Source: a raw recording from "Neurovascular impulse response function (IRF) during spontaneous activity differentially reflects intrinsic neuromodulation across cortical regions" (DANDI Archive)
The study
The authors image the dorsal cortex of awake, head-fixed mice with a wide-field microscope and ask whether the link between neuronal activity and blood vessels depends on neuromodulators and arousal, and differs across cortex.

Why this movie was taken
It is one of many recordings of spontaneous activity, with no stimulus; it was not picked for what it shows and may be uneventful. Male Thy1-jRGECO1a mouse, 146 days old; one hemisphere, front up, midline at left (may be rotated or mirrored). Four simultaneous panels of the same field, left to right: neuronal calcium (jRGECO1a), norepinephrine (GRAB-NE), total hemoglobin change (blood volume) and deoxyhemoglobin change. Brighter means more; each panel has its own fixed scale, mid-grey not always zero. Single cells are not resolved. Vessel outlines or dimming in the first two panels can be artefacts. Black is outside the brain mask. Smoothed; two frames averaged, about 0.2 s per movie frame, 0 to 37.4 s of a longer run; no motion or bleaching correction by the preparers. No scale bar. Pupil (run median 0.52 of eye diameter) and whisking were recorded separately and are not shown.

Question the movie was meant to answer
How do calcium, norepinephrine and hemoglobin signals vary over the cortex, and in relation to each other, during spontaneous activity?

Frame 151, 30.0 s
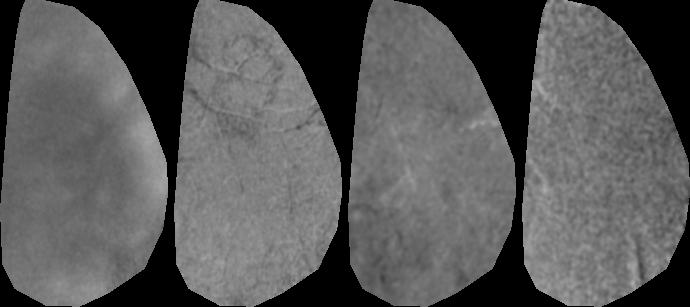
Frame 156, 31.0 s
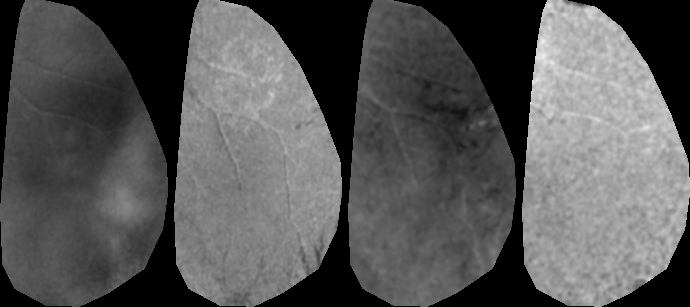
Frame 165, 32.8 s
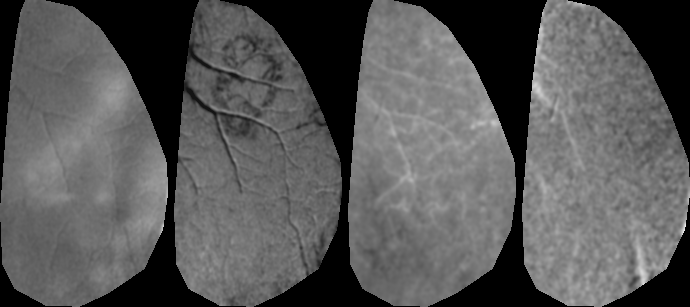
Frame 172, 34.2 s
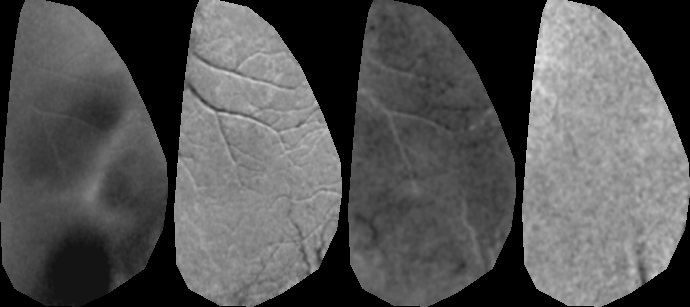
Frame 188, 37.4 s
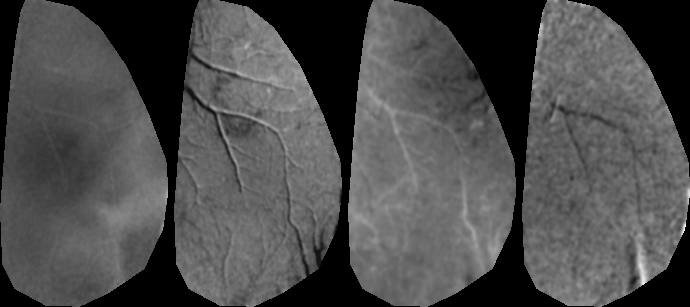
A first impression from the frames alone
One rounded posterior territory falls almost silent for about half a second while its neighbours keep firing. Seen: at 34.0-34.2 s a compact, nearly round posterior patch sinks to the display floor (notes: more than 6.8% below baseline). It does not travel between the two frames and is gone by 35.2 s. GRAB-NE, blood volume and deoxyhemoglobin show no matching disc at that moment, so absorption or a general loss of light is unlikely. Shallower troughs lie in about the same place at 1.2, 2.0-3.2 and 28.0 s, so this is a repeating local state. Known: cortical columns can enter brief OFF periods in drowsy animals, and eyelid closure or a luminance change can lower visual cortex firing. Inference: an area-confined OFF period, or a sensory effect of the eye closing, near the smallest pupil of the movie. Because display clipping sharpens the edge, true depth and border are unknown.

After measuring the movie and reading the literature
Visual-area calcium dips recur, within ordinary fluctuation
A round patch at the back of the mouse cortex, probably visual cortex, briefly dims in the calcium signal for about a second, but similar dips recur there and in other mice, other regions dip too, and none is deeper than ordinary random swings would give, so this need not be a special shutdown.

The claim of a special shutdown could not be upheld. The tests that would decide it directly (units, eye video, unclipped values) cannot be run here, and those that could be run came out against it.

The event itself is real. At 34.0 s a rounded posterior territory, 8% of the visible cortex, reaches the bottom of the calcium scale, having started at about 33.4 s, with a half-width near one second and no travel. Norepinephrine, blood volume and deoxyhemoglobin show no matching disc, and motion does not track it. Averaging two raw frames cannot create a dip that lasts ten, and no frame is repeated. Display clipping does create the sharp rim and hides the depth.

Two parts of the description need softening. The ring around the patch also falls to -4% and the rest of cortex to about -2.5%, so neighbours are less affected and not unaffected. 'Almost silent' is not shown: by the group's earlier pipeline the signal is change from the run average.

The dip repeats: at 1.6 and 28.0 s here, in the second run of this mouse, and clearly in two further mice, so 3 of 5 other movies, with one weak and one equivocal. An anterolateral patch of equal size reaches the floor at 35.6 s.

Is it more than ordinary variation? Surrogate traces with the same spectrum but random phases reach as low a minimum in 8-85% of draws over six of six movies (47% here). The distribution is not skewed to dark, and bursts in the same territory are larger. Against this reading, the event is the most negative value of the clip relative to the rest of cortex, posterior dips are somewhat more numerous than at the median position (I chose the centre for strong dips), and clipping blunts these tests in this clip.

The territory is posterior and probably visual, but a match to an area border is not established: event-free co-fluctuation maps overlap the patch by 0.84-0.86, a plain circle by 0.935.

Drowsiness is not supported. In this clip pupil falls modestly across the three dips (0.54, 0.50, 0.47), but the relation changes sign in other movies, and in the companion run two of three dips came at pupils above the clip median. A blink or saccade remains untested.

My account, about 80%, is the low side of ordinary regional fluctuation. Area-local ongoing activity is published (PMC6510533), as are spontaneous V1 5-Hz bouts of similar length (PMC12894671), which 5 frames/s cannot resolve. What is left as new is an example. The source paper was not found; its record does not mention this.

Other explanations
1) Local OFF period or local sleep: about 7%. Needs units or LFP, not available. For: confined, does not travel; pupil was 0.47, below the 0.52 run median, and within this clip pupil falls across the three dips (0.54, 0.50, 0.47; r=+0.29 between pupil and per-bin minimum contrast, 25 bins). Against: r is -0.24, +0.12 and -0.10 in the other three movies with pupil data; in 042 two of three dips came at pupil 0.66 and 0.70 against clip median 0.63; about 1 s is long for an OFF period.
2) Blink, lid closure, saccade or grooming: about 10%. Needs eye video, not available. For: posterior location. Head-fixed mice make about 3 saccades a minute and non-preferred V1 neurons fall below baseline (PMC9534749). Against: those effects last tens of ms and are mixed with excitation; the group's earlier microscope shields illumination from the eye, assumed similar here.
3) A 3-5 Hz visual-cortex oscillation bout: a possible mechanism within the best explanation, untestable at 5 frames/s.
4) Post-burst undershoot as the general cause: not general. Bursts at 26.2 and 29.6 s precede dips by 1.8 and 1.6 s, but those at 8.2 and 12.8 s are followed only by about -1.5%, and the 34 s dip follows no burst.
5) Optical, haemodynamic or motion artefact: about 3%. Raw frames not available.

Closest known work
NEAREST: PMC6510533 (opened, keyword passages): widefield voltage and calcium in mice; ongoing fluctuations are local to individual areas, with monocular V1 less bilateral than others. Same: spontaneous area-scale swings. Differs: task setting, both hemispheres, does not single out compact negative dips in the passages read. Left as new: only an example of the negative side, in jRGECO1a with NE and haemoglobin recorded together.
PMC10015011 (opened passages): awake cortex has more local source, sink and saddle waves than under anaesthesia. Differs: phase-based voltage.
PMC12894671 (opened passages): spontaneous 5-Hz bouts in V1 (median 540 ms) in awake mice; visually evoked cycles include hyperpolarisation of the whole V1 pyramidal population. Same: visual area, similar duration. Differs: voltage, also retrosplenial.
PMC9534749 (opened passages): saccade modulation of V1, including suppression below baseline. Differs: single units, tens of ms.
PMC12632314 (opened passages): induced OFF periods in awake mice; cites sporadic local sleep after long wakefulness. Differs: sleep deprivation, electrophysiology.
PMC11177117 (opened passages): method of the same lab.

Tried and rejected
Absorption shadow: no disc in HbT, HbR or NE. Motion: r=-0.01. Duplicate frames: none. Post-burst undershoot as general rule: fails. Drowsiness dependence: inconsistent sign over 4 movies. Area-border match by seed map: a plain circle fits better, so dropped; the tuned Dice values of a check should not be used as border evidence. Unusual depth: not beyond surrogates in 6 of 6 movies. Small-scale local-peak census did not rank this broad patch among the strongest; equal-size discs used instead. Decoding script failed once on an import. One search refused, budget spent.

